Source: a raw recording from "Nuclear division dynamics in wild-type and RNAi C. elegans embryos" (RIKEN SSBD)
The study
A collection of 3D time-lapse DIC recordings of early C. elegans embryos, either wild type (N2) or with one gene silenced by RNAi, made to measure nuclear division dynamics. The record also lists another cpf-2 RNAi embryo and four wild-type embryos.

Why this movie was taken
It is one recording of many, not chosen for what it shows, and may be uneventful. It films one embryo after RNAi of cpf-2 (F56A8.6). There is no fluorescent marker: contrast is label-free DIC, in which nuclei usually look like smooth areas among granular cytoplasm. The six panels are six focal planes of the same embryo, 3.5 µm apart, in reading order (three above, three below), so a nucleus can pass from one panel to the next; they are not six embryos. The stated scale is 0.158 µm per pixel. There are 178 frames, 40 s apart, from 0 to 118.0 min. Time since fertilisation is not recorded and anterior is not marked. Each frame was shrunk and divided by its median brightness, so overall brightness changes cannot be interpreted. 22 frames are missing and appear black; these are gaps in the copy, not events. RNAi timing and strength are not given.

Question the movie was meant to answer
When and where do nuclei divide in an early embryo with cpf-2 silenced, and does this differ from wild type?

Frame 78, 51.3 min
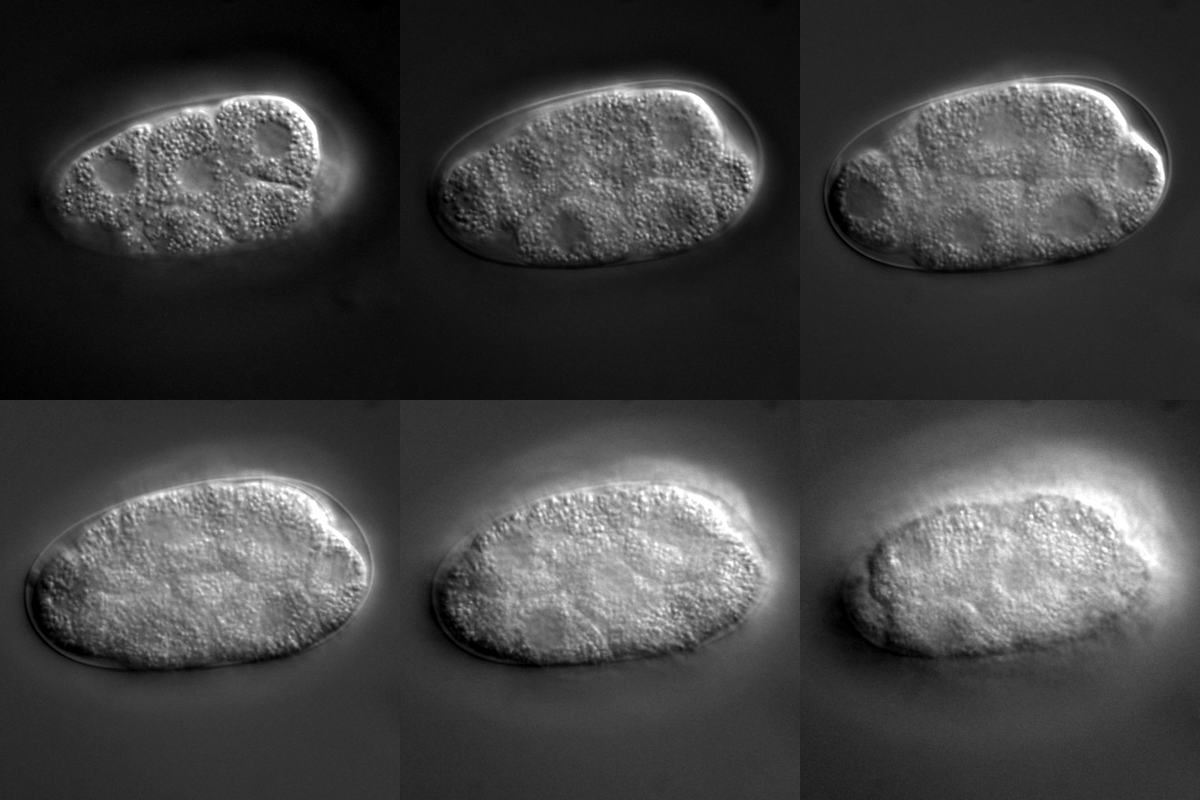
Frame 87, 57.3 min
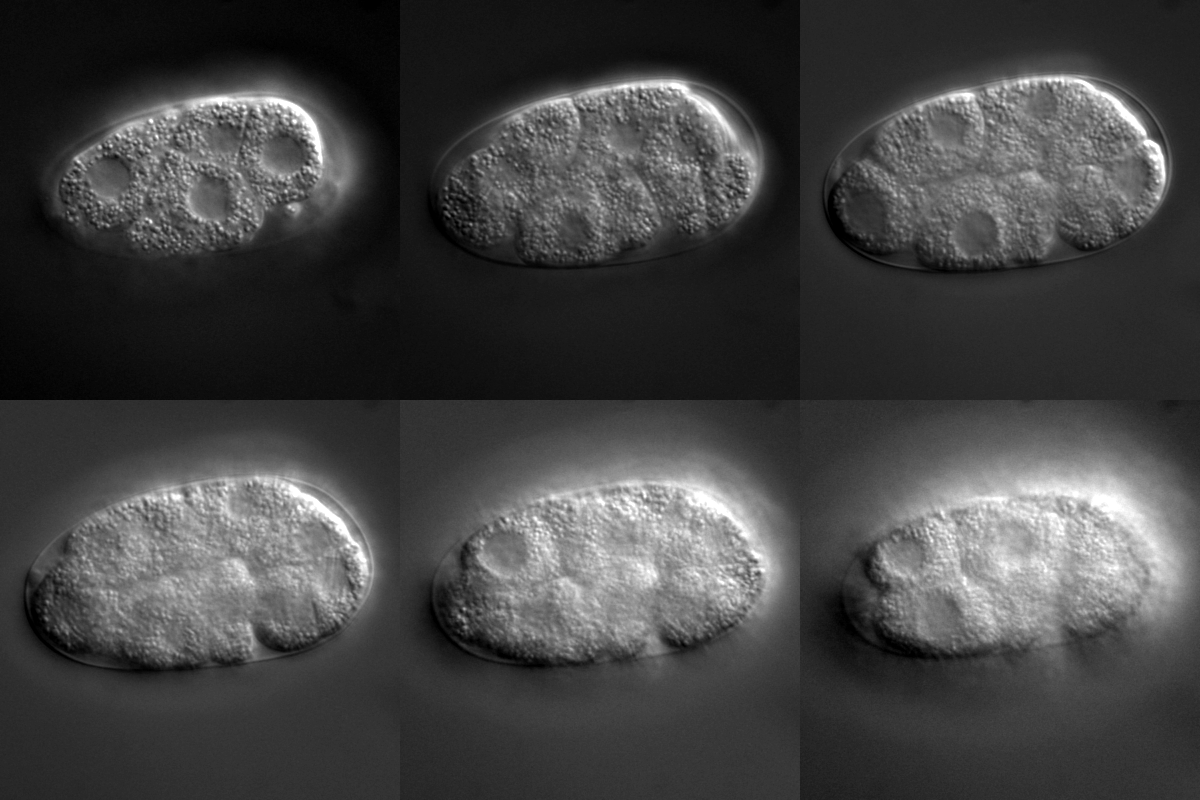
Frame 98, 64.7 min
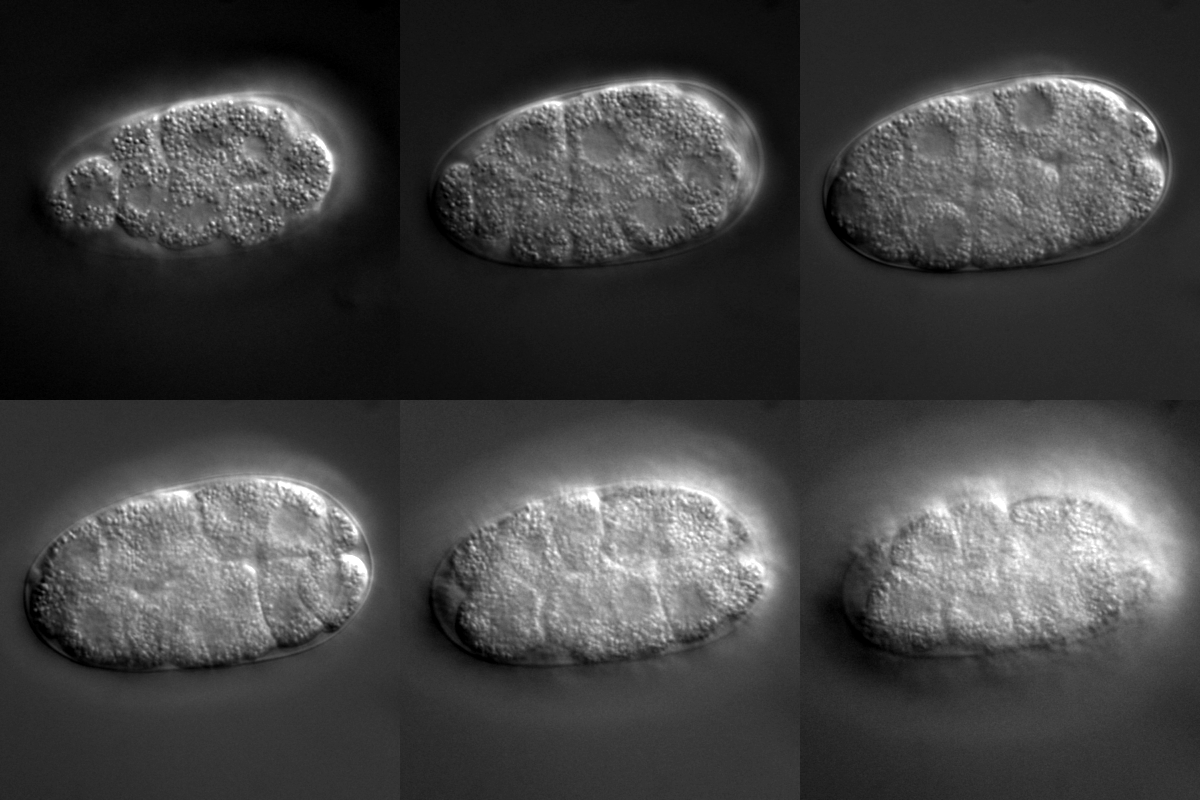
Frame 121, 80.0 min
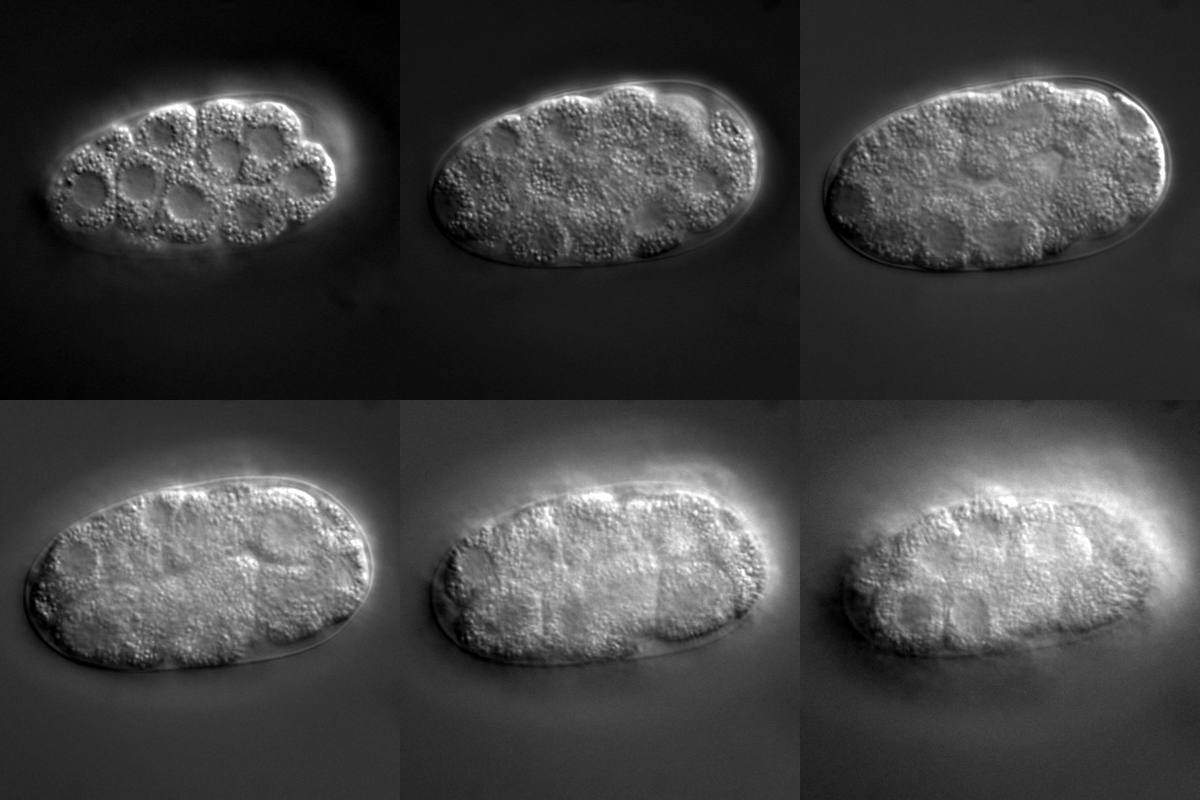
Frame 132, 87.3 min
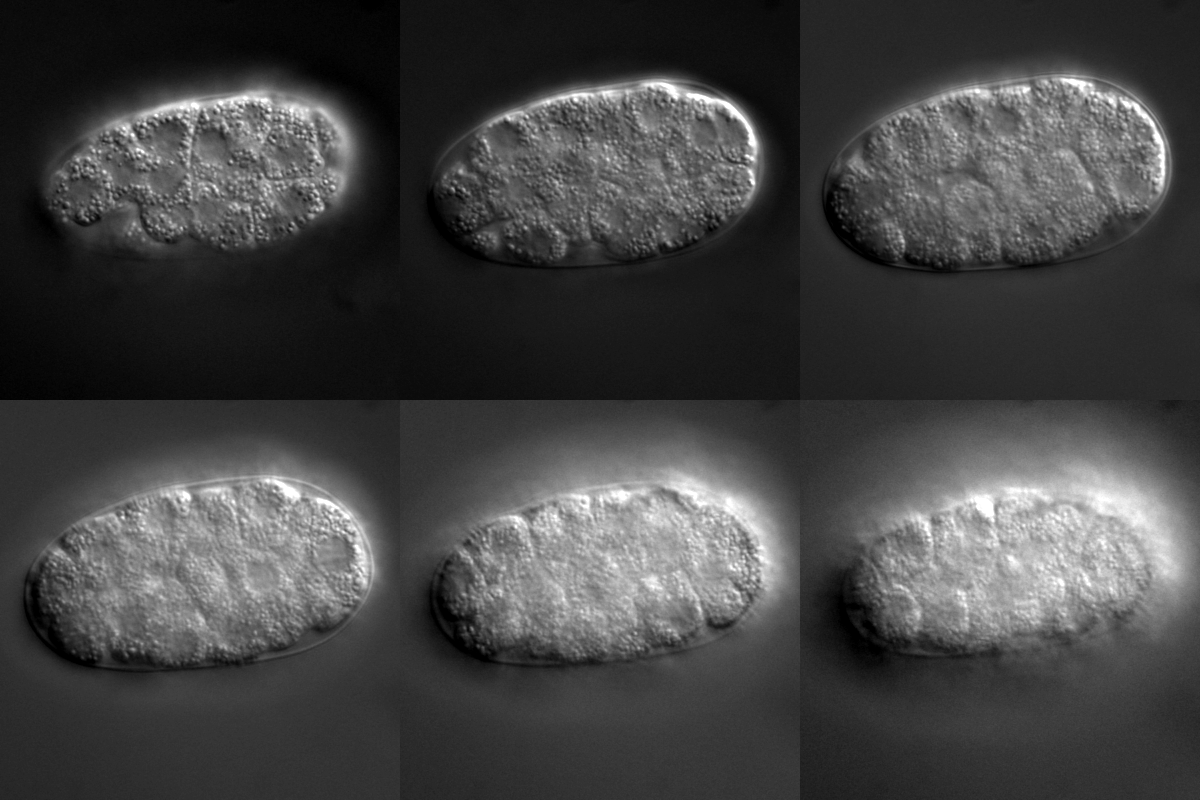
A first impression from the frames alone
Probable E daughters divide after about 30 min, before the neighbouring AB round and without visible ingression. Frames: Ea and Ep nuclei re-form at about 54-55 min and stay nearly in place from 65 to 79 min. They lose contrast at 80-82 min. Ea rounds up at the surface at about 81-83 min, and smaller nuclei occupy the sites by 85-87 min. The MS daughters in the same embryo took about 21 min, so the E/MS cycle ratio is about 1.4. Established (cited in the notes): wild type is 40-42 against 22-24 min, a ratio near 1.75, with Ea and Ep internalising before they divide. Because the ratio is internal to the embryo, a general temperature or speed effect does not explain it. Inference: the gap phase or mitotic-entry delay specific to endoderm is weakened, perhaps because new zygotic transcripts are poorly 3'-processed after cpf-2 RNAi. Following the wrong cells in DIC is the main alternative.

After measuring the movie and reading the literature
Gut precursor cells divide too early, without sinking in
In one worm embryo with the RNA-processing gene cpf-2 silenced, the two gut-precursor cells divided after about 28 minutes while still close to the embryo surface, whereas in one untreated embryo measured the same way they had moved inward and waited about 35 minutes.

Tests that could not be run come first: no fate or transcript marker, no knock-down measure, and two of four wild types and half of the second cpf-2 embryo could not be assigned. The cause is therefore untested.

In wild-type C. elegans the two daughters of the gut founder cell E pause in a long cycle and sink inside before dividing. The reader suspected that this cpf-2 RNAi embryo did neither. Tracing it forward from four cells supports that for 2 of 2 E daughters.

EMS is the top (ventral) cell; MS and E cleave at f79-80 and f81-82. Ea and Ep then sit under the ventral surface. A smoothness-based track follows both back to E cleavage; Ea loses its nucleus at f122-123 and Ep at f124, matching rounding and small daughter nuclei seen by eye. The weak link is Ep around f88-97. The cycle is about 28 min, against about 21.5 min for MS daughters: ratio about 1.3. Ten tracks taken as AB16 end 4-10 frames later. Ea and Ep move only 2 and 0.6 um inward.

The same measure finds the normal case. In wild-type 030305_02 one E daughter is held until f134-135, about 35 min (ratio about 1.8), with or after the AB round; its sister's signal is weak. In 030213_03, traced numerically, E daughters are lost at f132 and f135, one having moved 7.4 um. In the other cpf-2 embryo one probable E daughter divides after about 26 min; its sister was not found.

Each plane was read separately, without projection or averaging; contrast normalisation cannot move a division by ten frames. Missing frames cost a few frames and hit Ep's track. Coarse planes limit the ingression claim.

A uniform speed-up does not explain the changed ratio, but the AB16 cycle also looks shorter, so the effect may not be confined to endoderm.

The phenotype is familiar. Mutants that fail to make gut divide E daughters early and do not gastrulate, and wee-1.1 loss shortens this cycle from 42 to 32 min (PMC4152275). RNA polymerase II or SIG-7 depletion blocks gastrulation. The best reading is a weakened zygotic endoderm programme (inference, about 60%), with poor 3' processing a plausible cause. What is left as new is only the link to cpf-2, not found in 8 searches.

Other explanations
Probabilities overlap and are judgements.
1. Wrong cells followed: about 5%. Against: track back to E cleavage, MS identified separately, both sisters divide within about 1 min. For: Ep's weak stretch and black frames.
2. Loss of zygotic cycle lengthening in several lineages, E being the most visible: about 25%. For: AB16 cycle somewhat shorter. Against: MS not shortened.
3. E partly MS-like through the P2-EMS/Wnt signal: about 10%. For: ratio closer to 1, little ingression. Against: E2 still longer than MS2; fate not tested.
4. wee-1.1-like timing defect only, fate and ingression intact: about 5%. For: interval near the published wee-1.1 10 min. Against: little inward movement here.
5. Ordinary embryo-to-embryo variation, or temperature combined with variation: about 10%. Against: published spread is 2 min SD on 42 min, and the ratio is internal. For: one secure embryo, two usable wild types.

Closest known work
Nearest, PMC4152275 (opened at keyword passages): wild-type 2E cycle 40-42 min against 22-24 min for 2MS; in wee-1.1 mutants 2E is 32 min and comes 10 min after 2MS instead of 19. It states that mutants failing to make intestine tend to divide E daughters early and do not initiate gastrulation. Same: early 2E division, MS-to-E interval 7.7 min here against 17 min in our wild type. Differs: E-specification/wee-1.1 mutants, not cpf-2; wee-1.1 embryos gastrulate. Left as new: only that a cpf-2 RNAi embryo shows it.
PMC4991786 (opened at keyword passages): gastrulation is 'a sensitive indicator of zygotic transcription defects'; ama-1 and sig-7 RNAi give 92.5% and 86% gastrulation-defective embryos. Same: loss of a co-transcriptional RNA factor with failed internalisation. Differs: P4 position scored, different gene, no E2 timing in the passages read.
PMC4117776 (abstract only): mouse CstF-64 loss lengthens G1 in stem cells; opposite direction, different system.
RNA polymerase II antisense work on early E-daughter division is a recalled lead, not found by checks or 35 and untested.

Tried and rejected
Automatic seeding of all nuclei with birth/death times: useful for the AB round, but tracks jump between neighbours and births are unreliable (many stop at f94 beside black frames), so births were taken from visible cleavages. Short-lived tracks ending f103-105 in the wild type were treated as tracking failures. MS timing was not recovered in 030213_03, nor securely in the second cpf-2 embryo. E could not be assigned in 030218_05 and 030131_02. Pictures ran out after a check, so later traces are numerical only. A possible second E daughter in the other cpf-2 embryo (lost f128) was rejected because a nucleus was already there at f80, before E divided; if it were the true sister, that embryo would count against the early division. Ingression was judged from in-plane movement, as 3.5 um plane spacing is too coarse for depth.

